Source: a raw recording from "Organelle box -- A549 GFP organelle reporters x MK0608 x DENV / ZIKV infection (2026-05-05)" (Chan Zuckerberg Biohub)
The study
Live A549 human lung adenocarcinoma cells, each well carrying one GFP organelle marker and one mCherry virus reporter, are imaged with or without dengue or Zika virus, in MK-0608 (an inhibitor of viral genome replication) or its solvent DMSO.

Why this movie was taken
It is one of 16 fields of well C3, uninfected with 30 µM MK-0608, an uninfected drug control; well C2 is the uninfected DMSO counterpart. Top left: GFP-TOMM20 (mitochondrial outer membrane), a maximum projection that may not span the cells' whole depth. Top right: label-free phase, one plane. Bottom left: mCherry pAL40, a DENV infection sensor; from general knowledge, such sensors are anchored in the endoplasmic reticulum and move into the nucleus once cut by the viral protease. Bottom right: merge, GFP green, mCherry magenta. Spinning-disk confocal, 0.353 µm per pixel; four frames at 0, 6, 12 and 18 h after the first frame, so cells can move, divide or detach unseen between frames. Fluorescence is shown with gamma 0.7 and fixed contrast; the brightest parts can saturate. Bleaching, drift and focus are uncorrected. The field was not chosen for what it shows and may be uneventful.

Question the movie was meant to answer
In uninfected cells under MK-0608, what do the mitochondria, the virus reporter and the cell layer look like over 18 h, and does anything change?

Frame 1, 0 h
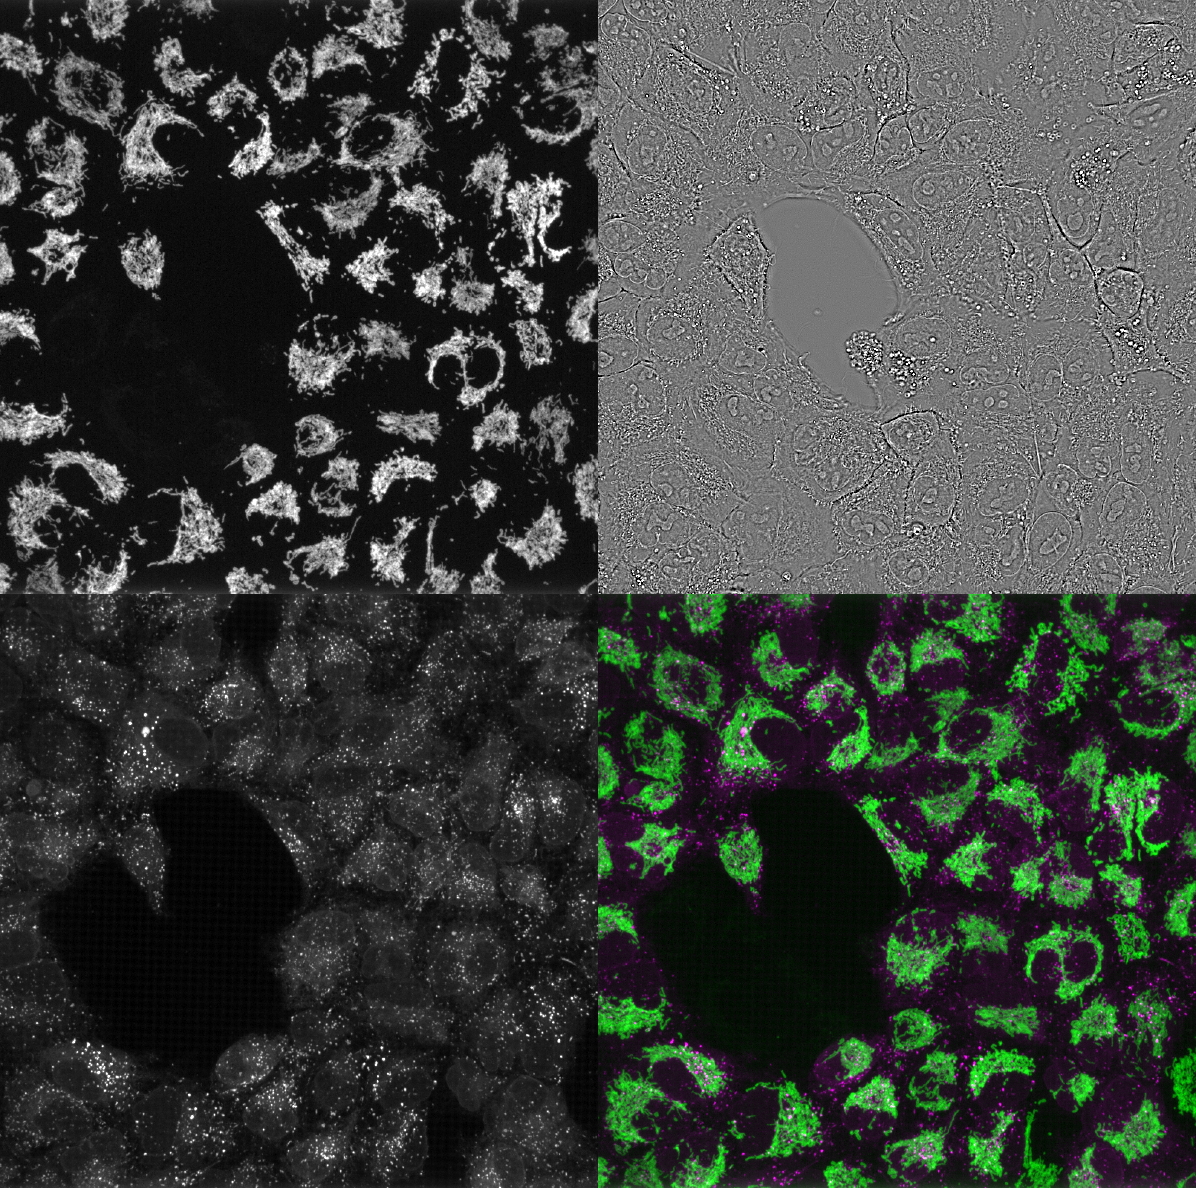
These A549 cells form a nearly confluent epithelial sheet around one cell-free gap of about 2,000 µm². GFP-TOMM20 marks the mitochondrial outer membrane, where the TOM complex imports proteins. The mCherry sensor should stay anchored to the ER and enter nuclei only if dengue protease cuts it. With no virus present, MK-0608 has no viral polymerase to block, so this well tests whether the drug itself, or time in culture, disturbs mitochondria, sensor or sheet.

At the start the cells look largely healthy: they lie flat, with clear nuclei and nucleoli in phase. Their mitochondria are mostly threadlike and gathered beside or around the nucleus, often as crescents, with little sign of widespread fragmentation. The sensor gives a faint cell-wide haze, rims around some nuclei as an ER anchor predicts, and many cytoplasmic puncta, perhaps aggregates or reporter in lysosomes. No nucleus stands out strongly, as expected without protease.

The area dark in both fluorescence channels is larger than the gap. Phase shows spread, nucleated cells along its lower left side, so these neighbours carry almost no GFP or sensor, probably a clone that lost or silenced both; smaller dark spots elsewhere also hold nucleated cells. At the gap's edge sits a rounded, vesicle-filled body about 12 µm wide with almost no sensor or TOMM20, perhaps a dying cell or a fragment. The adjacent granular cluster is different: its droplets lie in the cytoplasm of an expressing cell with a clear nucleus and threadlike mitochondria, so they are more likely lipid stores, which A549 cells can build up (PMC5085087), than a sign of death.

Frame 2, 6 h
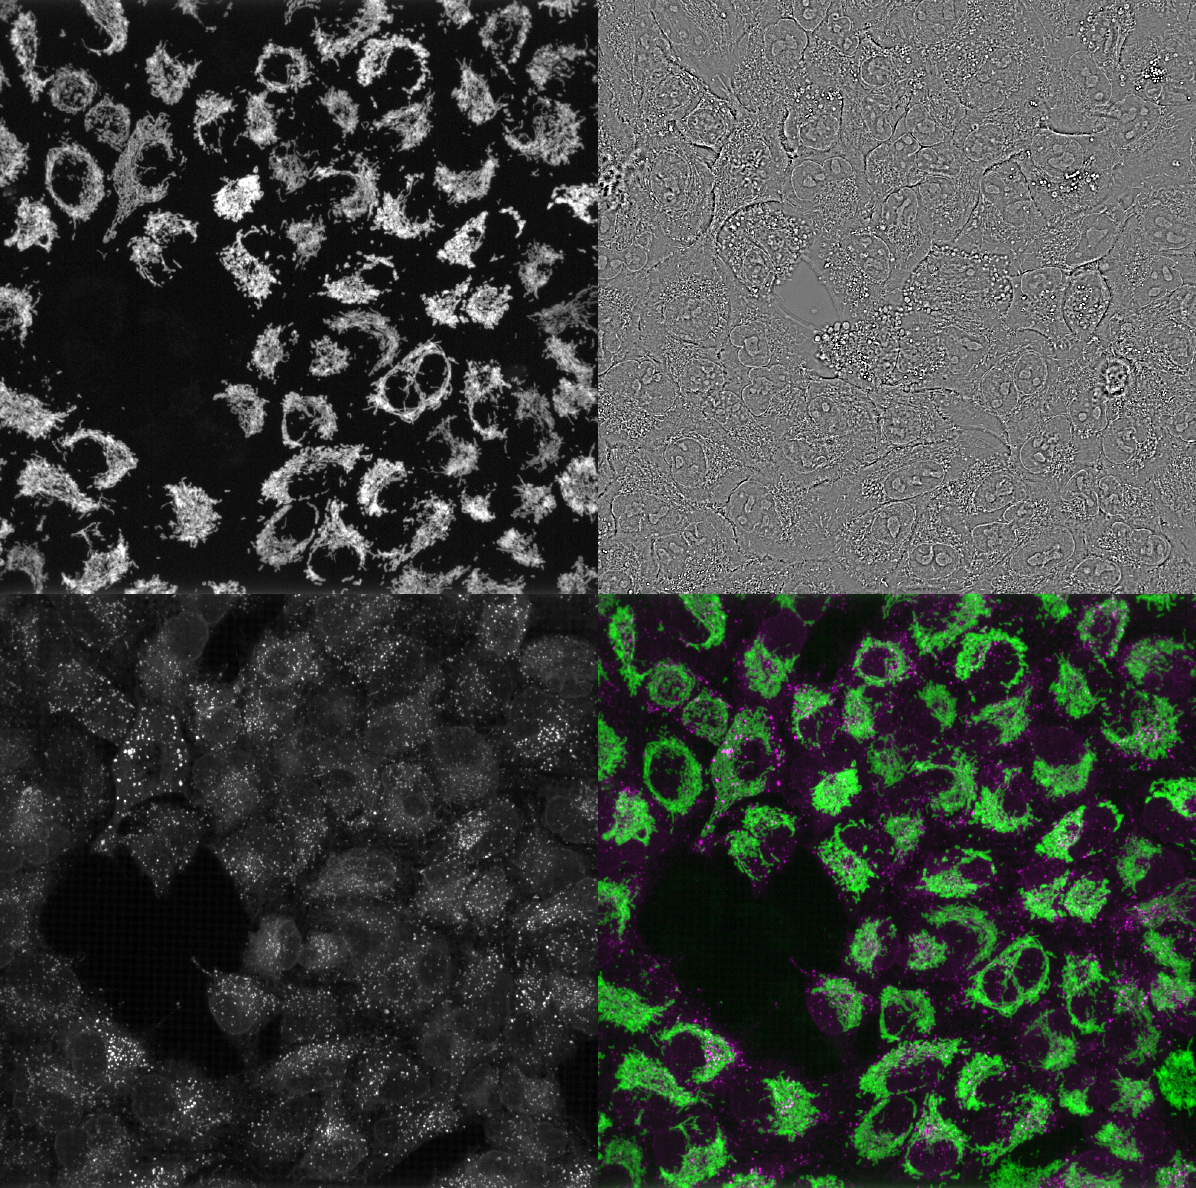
The sheet is closing its gap: the bare area has fallen from about 2,000 to about 250 µm² in 6 h. The TOMM20-positive, granular cell on the gap's left margin has been replaced by a wider pair: two nuclei and two separate mitochondrial masses, with a boundary between them, lie where one mass lay before. That cell has probably divided, though a neighbour may have moved in. Sensor-positive cells have also advanced from the right, one with a thin protrusion pointing inward. Closure is therefore probably crawling and spreading into free space, helped by at least one division. The region dark in both markers has lost more area than the gap itself, so expressing cells have also gained ground from their non-expressing neighbours, which phase shows across most of what remains.

The rounded vesiculated body is no longer distinct. Droplet-packed, flat cells occupy that edge, and the expressing ones keep threadlike mitochondria and clear nuclear outlines, so the droplets themselves do not signal death; the body may have respread, detached or been overrun. A new rounded object elsewhere, with no sensor and only blurred GFP, could be a dying cell or debris.

Mitochondria remain mostly threadlike, perinuclear crescents and rings, without sheet-wide fragmentation. The sensor shows somewhat fewer bright puncta, its haze is unchanged, and it does not clearly enter nuclei. MK-0608 is therefore not visibly preventing movement or disrupting mitochondria.

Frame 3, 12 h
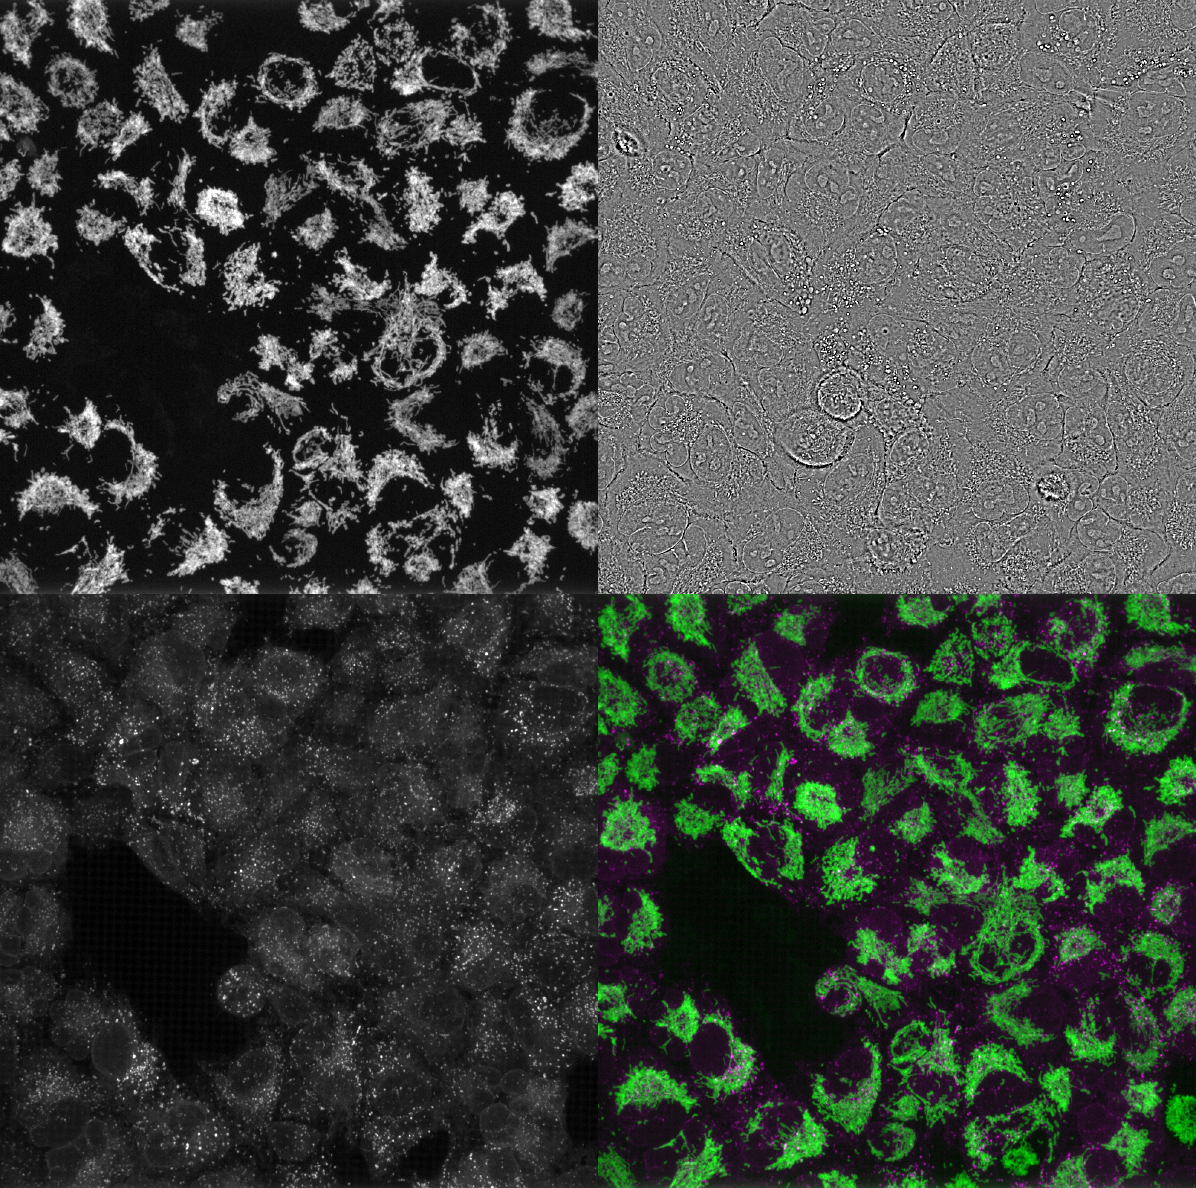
The sheet has finished closing its gap: phase now shows cells or their thin margins across the former opening, probably through continued crawling and spreading. The patch lacking TOMM20 and sensor has narrowed to about 3,500 µm² but persists beneath continuous cell cover, strengthening the case for non-expressing cells. The expressing pair on its upper right border has stretched along that edge: two elongated nuclei lie side by side, with a mitochondrial mass on the outer flank of each, as expected of sister cells, or of one binucleate cell.

Two adjacent cells beside the closed gap have rounded. The smaller carries large sensor puncta and a crescent of threadlike mitochondria, whereas the larger lies within the dark patch and carries almost no marker, so the two are unlikely to be sisters of one division. Mitotic rounding or early detachment could explain either; threadlike mitochondria argue mildly against full mitosis in the smaller, since mitochondria in many cell types fragment then. Small refractile bodies elsewhere may be dead cells or debris, without widespread loss.

Mitochondria vary between compact clusters, crescents and spread threadlike networks, with no sheet-wide fragmentation. The sensor keeps its haze while bright puncta go on declining, and it shows no clear nuclear accumulation, so 12 h of imaging under MK-0608 brings no visible general toxicity or false infection signal.

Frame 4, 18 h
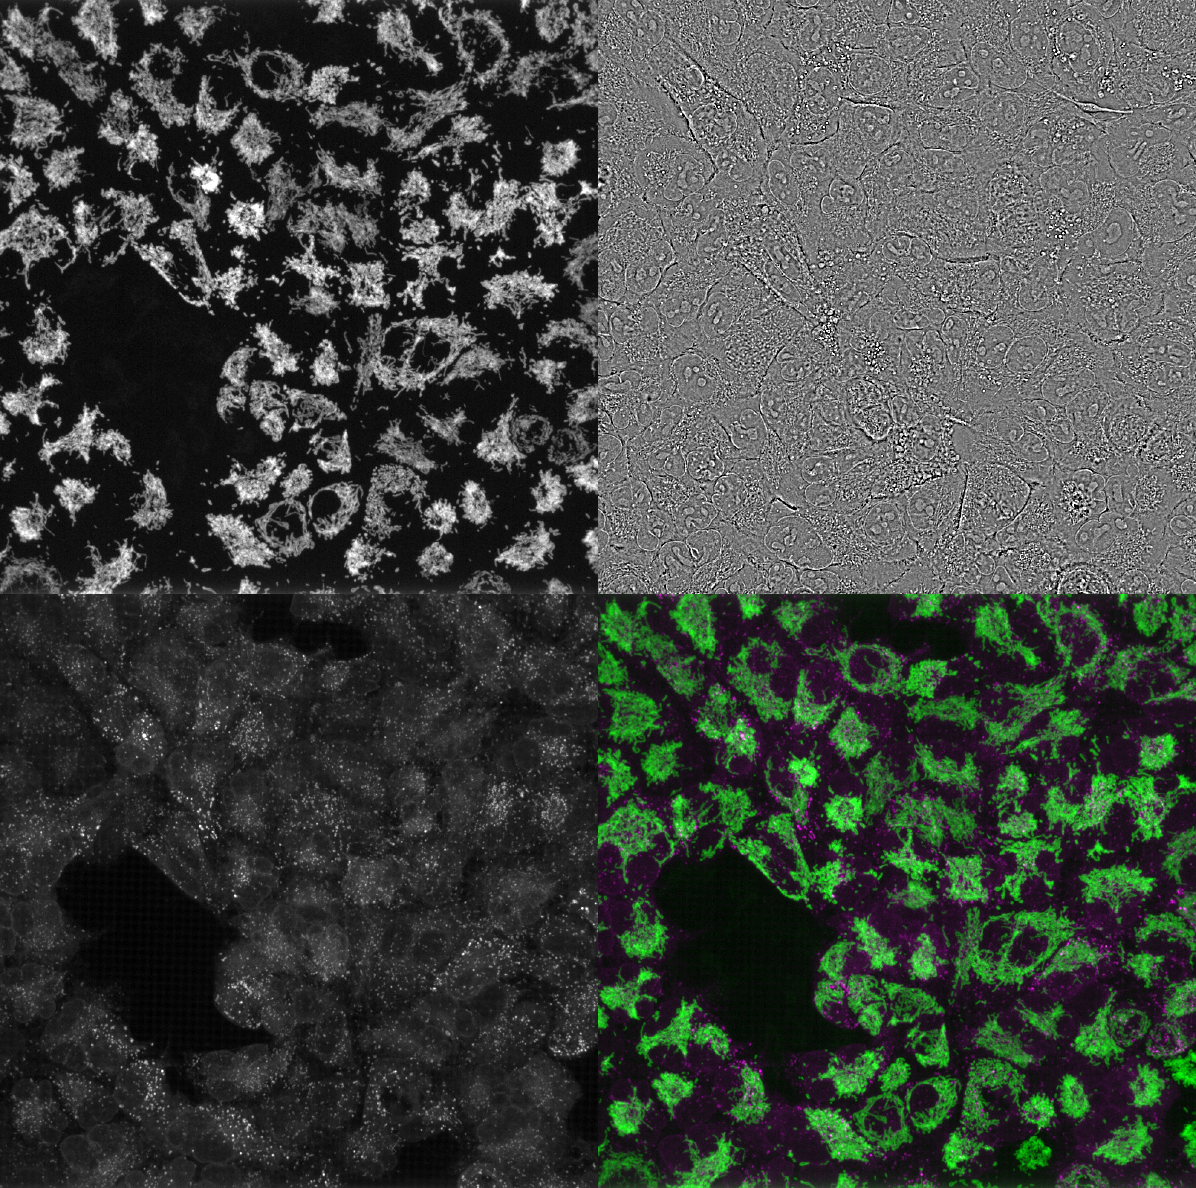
The sheet stays closed and its cells keep rearranging, with no spreading damage. Sensor-positive cells bulge into the right side of the patch lacking TOMM20 and sensor, with mitochondria close behind their leading edge, while the stretched expressing pair on its upper right border, still with two nuclei side by side, has narrowed. The patch changes shape more than it shrinks, losing about a tenth of its area, and phase still shows nucleated cells across it, as expected if expressing and non-expressing neighbours jostle for space.

Neither rounded cell is recognisable now. The bulge occupies the smaller one's place and holds a similar cluster of bright sensor puncta, so that cell has probably respread, with or without dividing; a compact, sharply outlined expressing cell lies beside it. The larger, marker-poor cell could have respread or detached. A granular body persists near where one lay earlier, probably a dying cell or debris.

Mitochondria remain mostly threadlike, and the share of short, separate pieces has not risen since 0 h; local differences probably reflect ordinary fission–fusion variation. Bright sensor puncta have thinned again, to fewer than half their starting density, while the haze has not dimmed and TOMM20 stays equally sharp. Focus loss or simple bleaching therefore explains this poorly, although bleaching of slowly renewed puncta could. No clear nuclear accumulation appears. Over 18 h, MK-0608 causes no evident general toxicity or false infection signal here.

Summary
These A549 cells behave as a living epithelial sheet that fills free space and keeps rearranging while its mitochondria stay largely intact. At 0 h, the sheet surrounded one bare gap of about 2,000 µm². By 6 h, neighbouring cells had covered nearly nine tenths of it, and by 12 h the sheet was continuous, probably through crawling and spreading, with at least one probable division at the margin. At 18 h it was still closed, and cells were still shifting along their borders.

GFP-TOMM20 showed mostly threadlike mitochondria held beside or around nuclei as crescents, rings or clusters, and the share of short, separate pieces did not rise. The mCherry sensor remained a cytoplasmic haze with puncta and did not clearly enter nuclei, as expected without dengue protease, but its bright puncta fell steadily to fewer than half. A patch of cells lacking both markers persisted throughout, narrowing and changing shape as expressing neighbours pushed against it. A few rounded or granular cells appeared or disappeared between frames, so their fates are uncertain.

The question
The movie answers this largely. All four frames show mainly threadlike, perinuclear mitochondria and a sensor without clear nuclear accumulation, so the drug and 18 h of imaging caused no evident general mitochondrial damage or false infection signal here. Two things did change. The cell layer closed its gap between 0 and 12 h, then stayed continuous while cells rearranged. Bright sensor puncta declined from the first interval onward while the haze held steady and mitochondria stayed sharp, so focus is an unlikely cause. Two uninfected DMSO fields also filled gaps, kept similar mitochondria and lost bright puncta at least as strongly, so none of this looks specific to MK-0608. Those fields began with much larger gaps, so closure speed, division and death cannot be compared closely. Few fields and 6 h intervals also miss brief or rare events.

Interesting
1. Cells in the central patch lack the sensor and show at most a faint perinuclear haze in the GFP channel, yet phase shows nucleated cells there and in smaller dark spots elsewhere. They may be clones that silenced or lost both reporters, or never carried them. I am confident of their presence, but not of their origin. Sorting double-negative cells and testing for both transgenes, then for reactivation, would distinguish these.

2. Many sensor puncta lie in the cytoplasm without infection, including unusually large ones in a cell above the gap at 0 h and a similar cell at 6 h. They could be aggregates or mCherry persisting in lysosomes, since mCherry resists acid quenching (PMC3931630). Their decline while the haze holds could mean clearance, or bleaching of a pool that is renewed slowly. The decline is clear; its cause is a guess. LAMP1 and ER co-staining, lysosomal inhibition and a field imaged only at 0 and 18 h would test it.

3. One expressing cell at the gap's left margin at 0 h became two nuclei with separate mitochondrial masses by 6 h, and these stayed paired at 12 and 18 h. Division is likely, with moderate confidence. Two other cells rounded side by side at 12 h, but one carried the markers and the other almost none, so they are probably not sisters. The marked one probably respread by 18 h. Imaging every 5–10 min with a DNA dye and a caspase reporter would decide.

